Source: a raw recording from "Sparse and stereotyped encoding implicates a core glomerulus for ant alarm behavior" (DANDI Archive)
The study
The authors image odour-evoked calcium signals in the antennal lobe, the brain's first smell centre, of living clonal raider ants (Ooceraea biroi), and ask how alarm pheromones are represented across its glomeruli and how alike this is between individuals.

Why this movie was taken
It is one of many recordings in the one-sided alarm pheromone set, in which ants receive alarm pheromones; general odorants and a paraffin oil control are also in the collection. Nobody chose it for what it shows, so it may be uneventful. A worker, 97-104 days into adulthood, expresses GCaMP6s in olfactory sensory neurons (ObirOrco-QF2, 15xQUAS-GCaMP6s; also ie1-DsRed); their axons brighten as calcium rises. 48% 4-methyl-3-hexanol is given from 2.3 to 7.3 s. Right antennal lobe; up is lateral, right is anterior, though the picture may be rotated or mirrored. Left: fluorescence, dim planes brightened. Right: largest rise over the first two volumes, black 0% or less to white +358%; falls are not shown, and movement or depth drift can cause speckle, patches or bright edges. Two-photon maximum projection of 8 of 33 planes (35-140 µm deep), so depth is lost; sideways movement corrected per plane. 40 frames, about 1.2 s apart, 0-47.18 s; 0.385 µm per pixel.

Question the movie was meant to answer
Does calcium in the antennal lobe change around this odour, and if so where, when and for how long?

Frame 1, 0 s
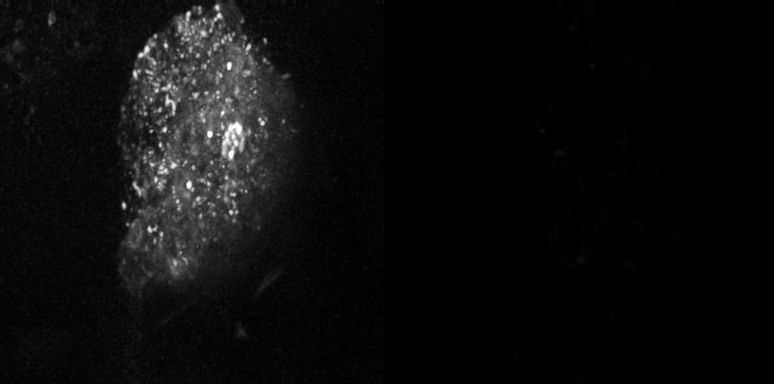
The olfactory sensory neurons of this worker's antenna send their axons into the antennal lobe, and the lobe is at rest before the odour arrives. In insects generally, neurons with the same odorant receptor converge on one or a few glomeruli, where they synapse onto projection neurons and local interneurons; clonal raider ants have about 500 glomeruli. An odorant opens receptor-Orco channels in the antenna, spikes travel down the axons, and calcium enters their terminals. GCaMP6s reports that presynaptic calcium, so the sensory input is visible but the unlabelled partner neurons are not. From 2.3 s, the experiment asks which glomeruli receive input driven by 4-methyl-3-hexanol, an ant alarm pheromone, and for how long.

Resting fluorescence fills the lobe with a diffuse haze of axons, studded with intense puncta and one compact bright cluster in its interior. The puncta could be axon swellings or reporter aggregates, and their brightness alone is not evidence of activity, because expression level and resting calcium both contribute. The rise map is almost black, with no glomerulus-sized patch. This volume helps define the baseline, so a near-zero map is partly built in; the few faint specks are most likely noise or slight movement.

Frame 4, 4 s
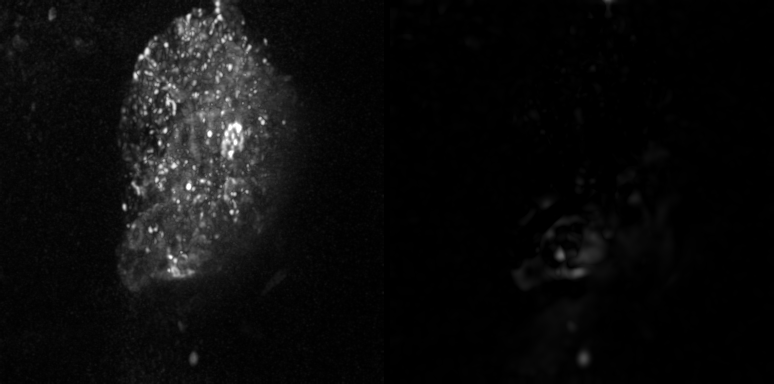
The sensory axons show no convincing calcium response yet, about 1 s after nominal odour onset. The three volumes since the start differ mainly at the lobe's nominally medial end, where a small group of puncta and a crescent of neuropil are brighter than at rest at 4 s; the rise map shows curved, partly ring-shaped patches there, well below the top of its scale. The previous volume, taken around odour onset, showed almost nothing in the same place.

Movement is the likelier cause. The medial end changes shape in this volume far more than the rest of the lobe, a spot outside the lobe, where no sensory terminals respond, came, went and returned in a different place from before the odour, and thin arcs along an edge are what tissue shifting in depth would produce. A very early, restricted spike-driven input to a few receptor types cannot be excluded; it should fill a compact area and then fade. The timing argues against it: in this laboratory's published recordings from the same species, volumes before about 6 s are treated as preceding typical responses (PMC11265976). The compact bright interior cluster barely changes, so its brightness still looks like a resting property.

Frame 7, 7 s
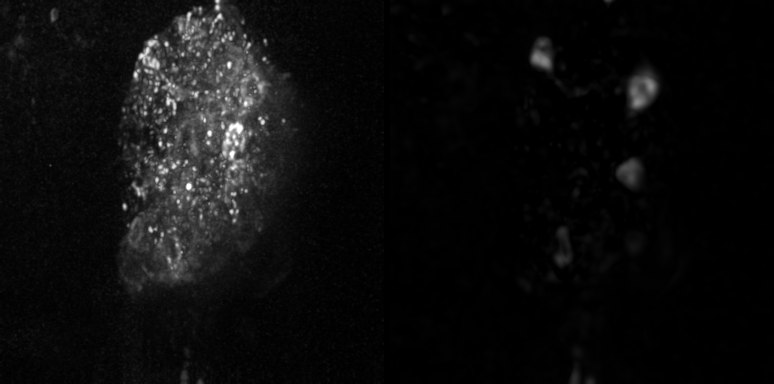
Calcium is now rising in the sensory axons of a few glomeruli, the first convincing response to the pheromone. The lateral glomerulus leads: a compact patch near the lateral end is clear at 6 s and more than doubles by 7 s, while two patches along the nominally anterior side grow from faint traces and nearly catch up within that one volume. All three fill glomerulus-sized areas, and neuropil at these places brightens too. Spikes in a few receptor types are probably opening presynaptic calcium channels. Most of the lobe stays dark, so the strong input is sparse. One anterior patch has a dim centre, perhaps because axon terminals lie mainly in its outer shell.

The response emerges nearly 4 s after nominal odour onset. Delivery delay could account for much of this: in the laboratory's published protocol air reaches the odour vial 3 s after the trigger (PMC11265976), though it is unclear whether the nominal time already includes that. Spike build-up and GCaMP6s kinetics may add to it.

The medial crescent vanished at 5 s, returned at 6 s and mostly vanished again, as movement would explain. A weak elongated medial outline is different: at 7 s the fluorescence shows a faint ring of puncta there that was not visible at rest, so it is uncertain but worth following.

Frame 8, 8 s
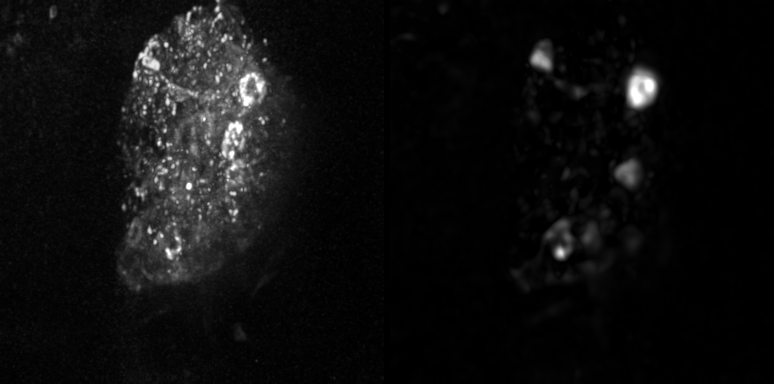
Sensory axons in the dim-centred anterior glomerulus are loading calcium fast: in one volume its signal more than doubles, part of its shell reaches the top of the scale, and the fluorescence now shows a bright ring. The other two responding glomeruli also keep rising but less steeply, the lateral one by about a third and the second anterior one by about half. Such uneven growth suggests their receptor types differ in sensitivity or firing dynamics, though inhibition of the terminals could also contribute. The persisting ring strengthens the idea that terminals line the glomerulus's shell.

A thin strand running inward from the lateral glomerulus, faint at 7 s, is clearer in both views. It may be an axon bundle supplying that glomerulus, with calcium rising along active fibres.

The odour nominally ended at 7.3 s, yet the response is still growing, which fits delayed delivery, lingering odour or slow indicator kinetics.

Medially, the elongated outline brightens with an intense spot at one end, and a compact neighbouring patch appears. In fluorescence the outline is now a distinct ring of puncta. Calcium may be rising in both, at the same time as in the three strong glomeruli, but this end and the tissue outside the lobe also shift in this volume, so movement may contribute.

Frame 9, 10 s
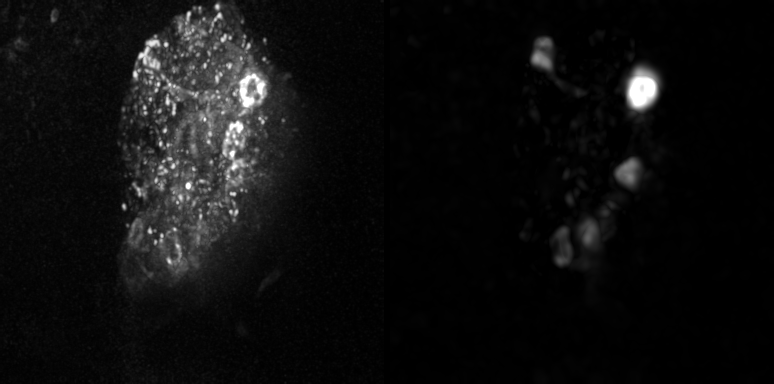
The sensory axons of the anterior ring glomerulus keep loading calcium more than 2 s after the nominal odour end. About half of its strongly responding area now reaches the top of the scale, so any further rise there is hidden. The dim core has shrunk in the rise map, yet fluorescence still shows a ring: terminals probably remain densest in the shell, as in honeybee glomeruli where sensory axons branch mainly in the outer region (PMC4148592), with core fibres or blur filling the centre.

The lateral glomerulus holds near its earlier level and the second anterior one gains a little, suggesting that calcium entry and clearance are almost balanced in the first and not quite in the second. The strand from the lateral glomerulus persists in place, supporting an axon bundle over speckle.

Medially, the intense spot disappears, so it was probably movement. The compact patch persists and strengthens into a glomerulus-sized area, making a weaker sensory input there plausible. The elongated outline beside it also remains, now a closed shell that matches a ring of puncta in the fluorescence, the same form as the strong ring glomerulus. It is probably a glomerulus too, though tissue at this end is still shifting.

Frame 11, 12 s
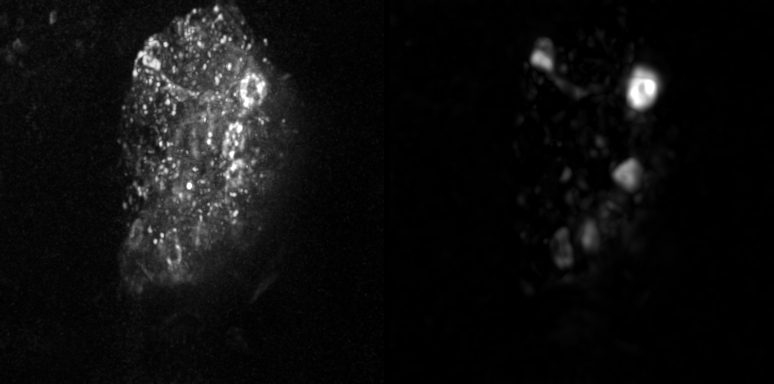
The sensory axons of the anterior ring glomerulus have begun to clear calcium faster than it enters, the first sign that the strongest response is past its peak. Its saturated area shrinks in each volume, to about a third of its 10 s extent by 12 s, the dim core reopens, and the fluorescent ring dims too. Spiking has probably slowed as odour leaves or the receptors adapt, letting calcium pumps win; GCaMP6s releases calcium slowly, so the true fall may have started earlier. The core's return supports fewer terminals there.

The lateral and second anterior glomeruli do not follow: both still rise, by roughly a seventh and a quarter since 10 s. Bleaching or a uniform loss of focus therefore cannot easily explain the ring's decline, and the glomeruli appear to differ in time course as well as strength. Speckle also increases at 12 s, however, so a change of depth may add to those rises. The strand from the lateral glomerulus becomes a little clearer.

Medially, the compact patch persists through a third volume at about its 10 s strength, further supporting weak input. The elongated outline beside it brightens and then dims but keeps its closed, shell-like form, in the fluorescence as well.

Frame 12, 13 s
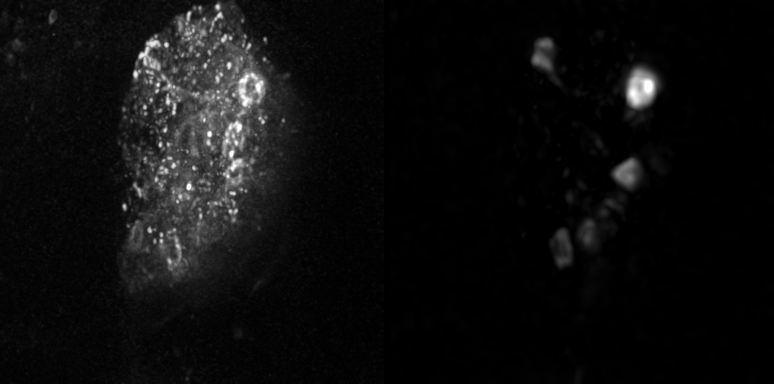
The sensory terminals of the anterior ring glomerulus keep losing calcium: most of its area is off the top of the scale, with one small spot beside the core still saturated. That spot may hold the densest or most strongly loaded terminals.

The other responding glomeruli step down in the same volume. The lateral glomerulus loses about a third overall, mainly in its inner half, while its outer half brightens slightly; the second anterior glomerulus falls by about a sixth, proportionally as much as the ring, which returns it to its 10 s level; and the compact medial patch falls by about a third while keeping its place. Waning pheromone drive in several receptor types could cause this. But so simultaneous a drop, uneven within the lateral glomerulus, with less speckle and a dimmer bright cluster that never responded, also fits tissue moving back after the 12 s shift, and probably includes it.

The inner part of the strand almost disappears, leaving a short stub, which fewer spikes or the same shift could explain. The elongated medial outline stays put and keeps its brightness, making a real response there more plausible.

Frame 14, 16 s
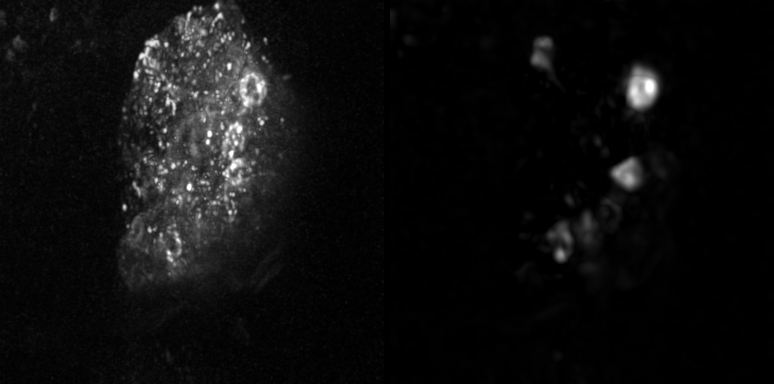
The sensory terminals of the strongest glomeruli are still well above resting calcium more than 8 s after nominal odour end. In the anterior ring glomerulus the decline has nearly stalled: the small spot beside the core stays saturated while the rest loses only a little. Lingering odour or continued firing could sustain this; in flies, sensory neurons given intense odour keep firing after the pulse ends (PMC4994068). GCaMP6s's slow calcium release would add to it.

The second anterior glomerulus holds at 15 s and then brightens by about 30% in one volume, to its strongest level so far. So abrupt a gain, long after the odour, probably owes something to depth, but the glomerulus has clearly not begun a sustained decay.

The strand from the lateral glomerulus lengthens again at 15 s, then shortens. Its loss at 13 s was therefore more likely a depth shift or noise than axons falling silent, though the lateral glomerulus itself is somewhat dimmer now.

At the medial end, the elongated outline breaks up and gains a bright spot within one volume, while its compact neighbour blurs with little change in strength. Tissue outside the lobe shifts too, so movement explains the sudden spot; a medial input remains plausible because both places stay above rest.

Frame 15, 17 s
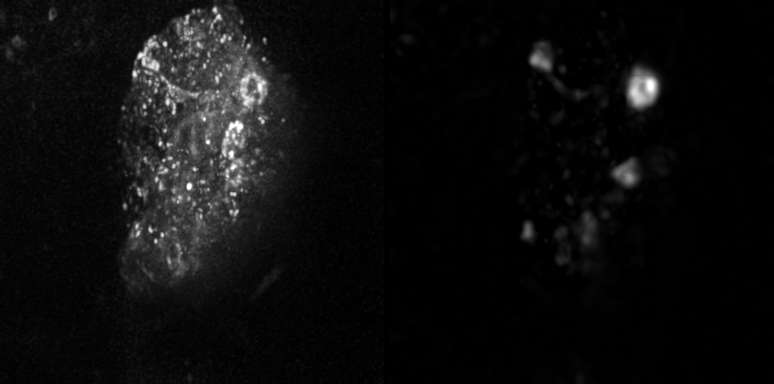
The sensory terminals of the anterior ring glomerulus are still clearing calcium slowly, nearly 10 s after nominal odour end. The saturated spot beside the core shrinks and the core opens a little more. The second anterior glomerulus loses almost a third of its signal in this one volume, far faster than the ring, which is too abrupt to credit to calcium removal alone.

The larger change is probably tissue moving in depth. A curved fibre bundle running inward from the lateral glomerulus becomes sharp in the fluorescence and longer in the rise map, just as speckle spreads through the lobe. That supports a real axon bundle, perhaps carrying this glomerulus's sensory input. However, its signal varies with depth, so the inference that calcium rises along it is weak. The lateral glomerulus's rebound of about a quarter is suspect for the same reason.

Medially, the elongated outline fades to about a third and its bright spot vanishes, and a new spot appears elsewhere, which favours movement for these changes. The compact patch persists at its previous strength.

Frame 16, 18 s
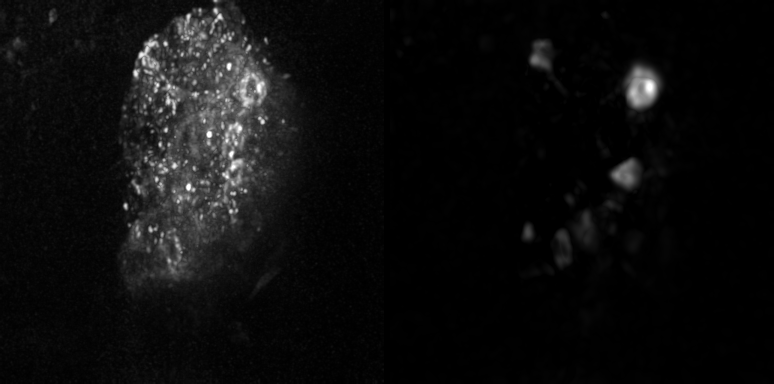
The sensory terminals of the anterior ring glomerulus still hold calcium well above rest almost 11 s after nominal odour end. Their slow clearance continues: the spot beside the core stays near the top of the scale while much of the surrounding shell dims slightly.

The second anterior glomerulus regains only a little of what it lost at 17 s, ending close to its 10 s level, so no sustained decay can be read from it yet. Its fluorescence shows a small, open ring around a dim core, hinting that its terminals also favour the shell, though a change of depth could reveal the same shape.

Tissue does seem to have shifted again. The curved bundle loses sharpness and most of its rise within one volume, speckle thins, and the compact bright cluster between the two anterior glomeruli dims. The lateral glomerulus falls by about a quarter, undoing its rebound, so its loss mixes possible calcium clearance with movement. Medially, the elongated outline returns where it was before, while the compact patch weakens in place; neither time course can be read volume by volume.

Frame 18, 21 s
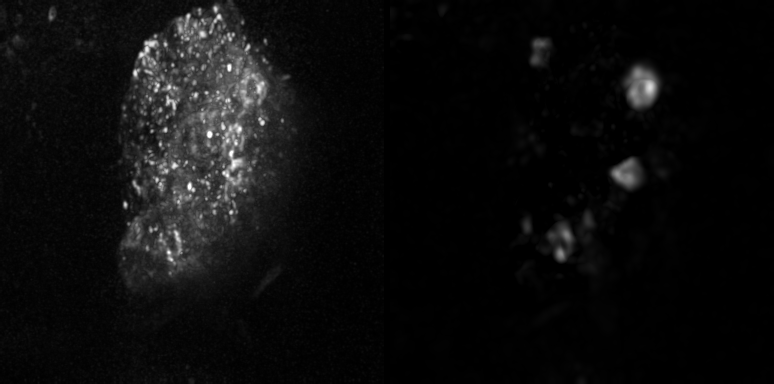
The sensory terminals of the anterior ring glomerulus keep clearing calcium, and for the first time since its peak no part of it stays at the top of the scale. The spot beside the core falls in both volumes and the surrounding shell dims with it, yet more than 13 s after nominal odour end it is still far above rest. A thin dark seam separates the ring from a cap on its lateral side, so the patch may include two adjoining glomeruli, although merging planes could draw the same line.

The second anterior glomerulus brightens by about a third at 19 s, close to its earlier maximum, then drops back to slightly above its 18 s level. These swings within single volumes probably come from depth, but their average has not fallen, so its decay still lags the ring's. The lateral glomerulus loses about a third over the two volumes and its strand is lost, consistent with clearance, depth shift or both.

Medially, the elongated outline suddenly gains two bright spots, much as it did at 16 s, which recurrent movement explains better than new pheromone input so late. Its compact neighbour shrinks to under a third of its 12 s strength, a decline that resembles a fading response.

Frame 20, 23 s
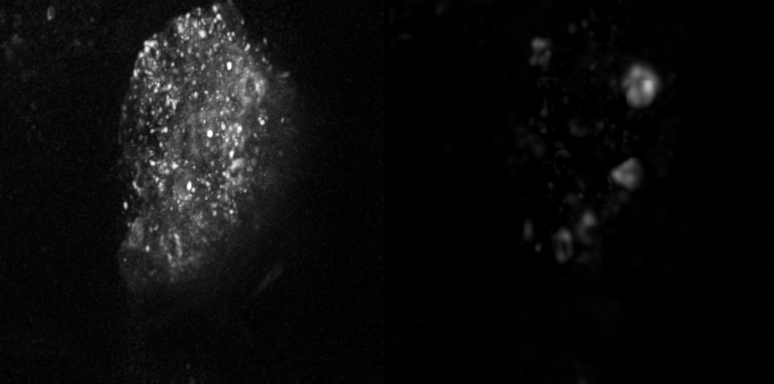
The sensory terminals of the second anterior glomerulus have now probably begun sustained calcium clearance, about 15 s after nominal odour end. The patch loses more than a quarter over the two volumes while keeping its shape and place, and falls below anything since about 8 s. The anterior ring glomerulus, which peaked much earlier, holds at 22 s and then dims in both its shell and the spot beside the core. Calcium removal thus seems to outpace entry in both, with the second glomerulus starting later. Speckle increases too, so a depth shift may add to these losses.

The seam across the ring persists, but the spot now has an unusually straight, square edge. That favours a join between merged planes and weakens my suggestion of two adjoining glomeruli.

The lateral glomerulus fades and breaks into small spots, so its decay cannot be separated from movement. Medially, the elongated outline's two bright spots vanish within one volume, as movement would predict, while its compact neighbour brightens slightly; that small rebound is not convincing new input.

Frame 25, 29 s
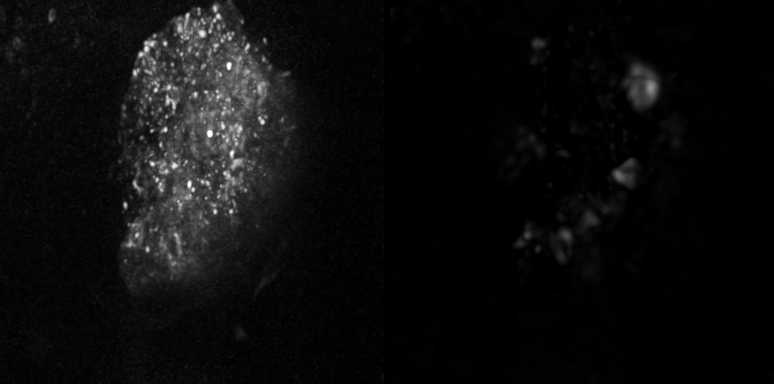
The sensory terminals of both anterior glomeruli keep clearing calcium gradually, but remain well above rest more than 21 s after nominal odour end. Over these volumes each loses about a third of what was left, so the second anterior glomerulus, which began later, is no longer decaying more slowly than the ring. Within the ring, the shell loses proportionally more than the spot beside the core, which now stands out more clearly. Tails this long probably reflect residual odour or firing and slow calcium removal as much as GCaMP6s kinetics.

The compact bright cluster between these glomeruli, which never responded, is now about 30% dimmer than at the start, while the lobe as a whole has lost only about 5%. Resting calcium may have fallen there, or the cluster may have moved out of focus; falls cannot appear in the rise map.

Tissue movement still distorts the picture. The ring's fluorescent outline blurs at 28 s, while a curved band at the lobe's medial edge appears from 24 to 27 s and then disappears; structures outside the lobe shift too. Part of the dimming may therefore be a depth change.

The lateral glomerulus is down to a small faint remnant, so little response is left there. Medially, the elongated outline fluctuates with these shifts, while its compact neighbour ends weaker than it was at 23 s.

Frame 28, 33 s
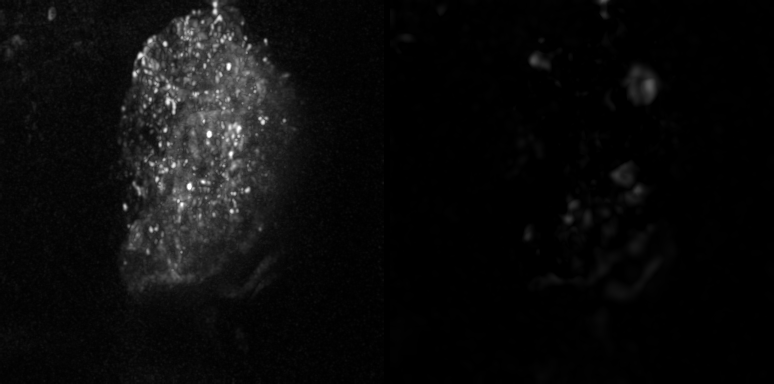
The sensory terminals of both anterior glomeruli still hold residual calcium more than 25 s after nominal odour end, and it is probably still clearing. The ring glomerulus loses about half of its remaining signal over these volumes; by 33 s its shell has faded and its core has opened, while the square-edged spot stays brightest, now more than twice the shell. The second anterior glomerulus falls by more than half in two steps, at 30 and 31 s, then holds.

Those steps are rather fast to credit to calcium removal alone, because the lobe is moving again. Curved bands emerge along its medial edge by 33 s, probably fibres or surface tissue entering the imaged depth. The medial elongated outline brightens at 31 s and is gone at 33 s, when its compact neighbour is also nearly lost among new spots. Near the lateral remnant, a brighter patch appears at 33 s slightly further inward, more likely displaced tissue than a renewed response.

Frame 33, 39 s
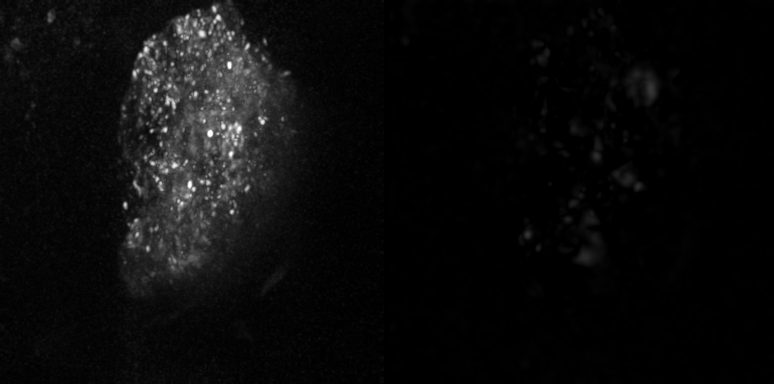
The sensory terminals of the ring glomerulus are still returning toward rest, with a faint excess of calcium left more than 31 s after nominal odour end, about a tenth of its peak. Its shell and brighter spot both dim gradually, and by 39 s the square edge of the spot has softened, though it is still more than twice as bright as the shell. The second anterior glomerulus roughly holds until 36 s, then fades slightly by 39 s. No glomerulus shows a convincing new rise, so these tails fit slow clearance, though added speckle at 39 s means movement may contribute.

The patch near the lateral remnant is gone by 34 s, supporting displaced tissue.

At the medial end, the new signals follow tissue position better than time: curved edge fibres show at 33 and 35 s, whereas a broad diffuse patch appears at 34 and 39 s, when that edge looks different. The lateral puncta meanwhile stay nearly fixed, so this end probably moves more. The broad patch lies nearer the edge than the earlier compact and elongated ones, so it says little about whether those were real input; both are now faint.

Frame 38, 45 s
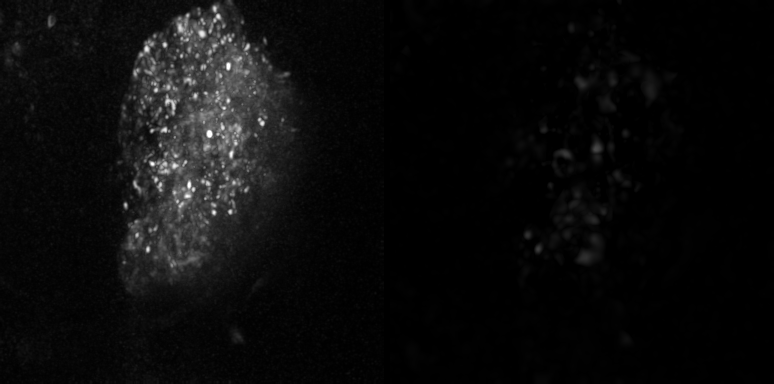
The sensory terminals of the ring glomerulus are now close to resting calcium, about 38 s after nominal odour end. Its shell fades over successive volumes until only a faint trace of the spot remains, which fits the end of slow clearance.

The second anterior glomerulus dims from 40 to 42 s in similar steps and loses its outline at 42 s. Clearance could account for so small a loss, but at the same moment a broad medial patch flares and fibres sharpen along the lobe's medial edge, so tissue probably moved in depth. When this glomerulus finally reached rest therefore cannot be timed.

The medial patch is absent at 40 and 41 s, strong at 42 s and weaker by 45 s, again following position rather than odour. A small ring in the lobe's interior emerges at 42 s and becomes clearer by 45 s. Faint arcs of it also showed at 22, 25 and 30 s, and each time it comes and goes with speckle, so displaced tissue is more likely than a late or spontaneous rise.

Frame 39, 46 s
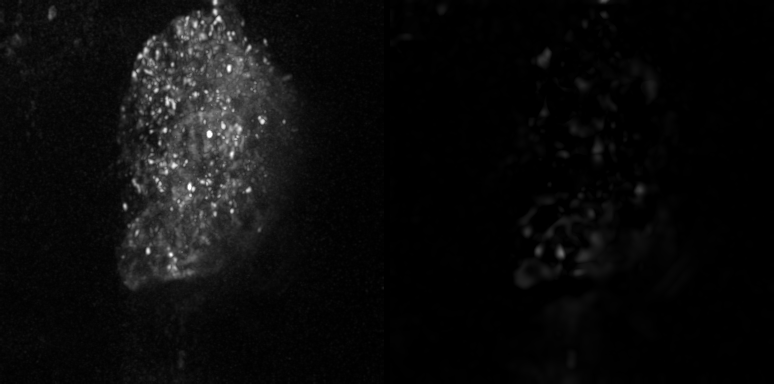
The sensory terminals of the anterior ring glomerulus are almost back to resting calcium, more than 38 s after nominal odour end: only a faint arc of shell and the dimmer remnant of its spot remain. The second anterior glomerulus shows no clear recovery.

The large change is tissue moving in depth, not new input. In one volume the lobe's medial border and the curved fibres near it sharpen and the structures outside that border are replaced by others, while most interior puncta barely change brightness. The rise map changes with them: the broad medial patch gains bright spots and arcs, and a small ring appears at the extreme medial end. A ring there could mimic a shell-filled glomerulus, but much the same set of arcs, spot and small ring showed at 4 and 6 s, before or as the response began, when this end was also displaced. It therefore marks a recurring tissue position rather than pheromone drive.

The small interior ring of 42 to 45 s shrinks to a faint arc in the same step, which further favours displaced tissue over a spontaneous response.

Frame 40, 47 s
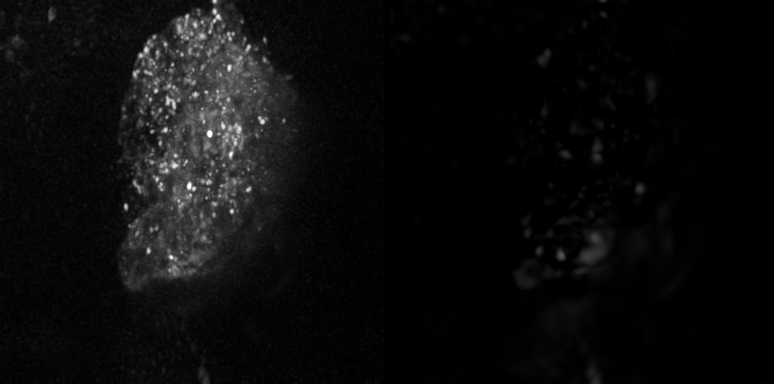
The sensory terminals of the anterior ring glomerulus have all but finished clearing calcium, nearly 40 s after nominal odour end. Its faint arc of shell is lost in this last volume, leaving only the dim elongated remnant of its spot, and neither of the other two strongly responding glomeruli recovers. The arc's last step may include some depth change.

The broad medial patch brightens while the small ring at the extreme medial end persists and tissue outside the lobe brightens. The tissue thus stays near its displaced position of 46 s, so these signals are not new pheromone input.

Overall, the movie supports a sparse response: three glomeruli whose sensory axons load calcium from about 6-7 s, the lateral one first. The ring is strongest, peaking near 10 s, though saturation hides its exact height; the second anterior glomerulus decays later, and the lateral one's decay is mixed with movement. Two weaker medial places, one compact and one shell-shaped, rose by 7-10 s and faded by about 33 s at fixed positions, so they are probably real input whose time course movement distorts. The long tails probably reflect residual odour or firing together with slow clearance and GCaMP6s kinetics. With one trial and no control in this movie, odour specificity remains untested.

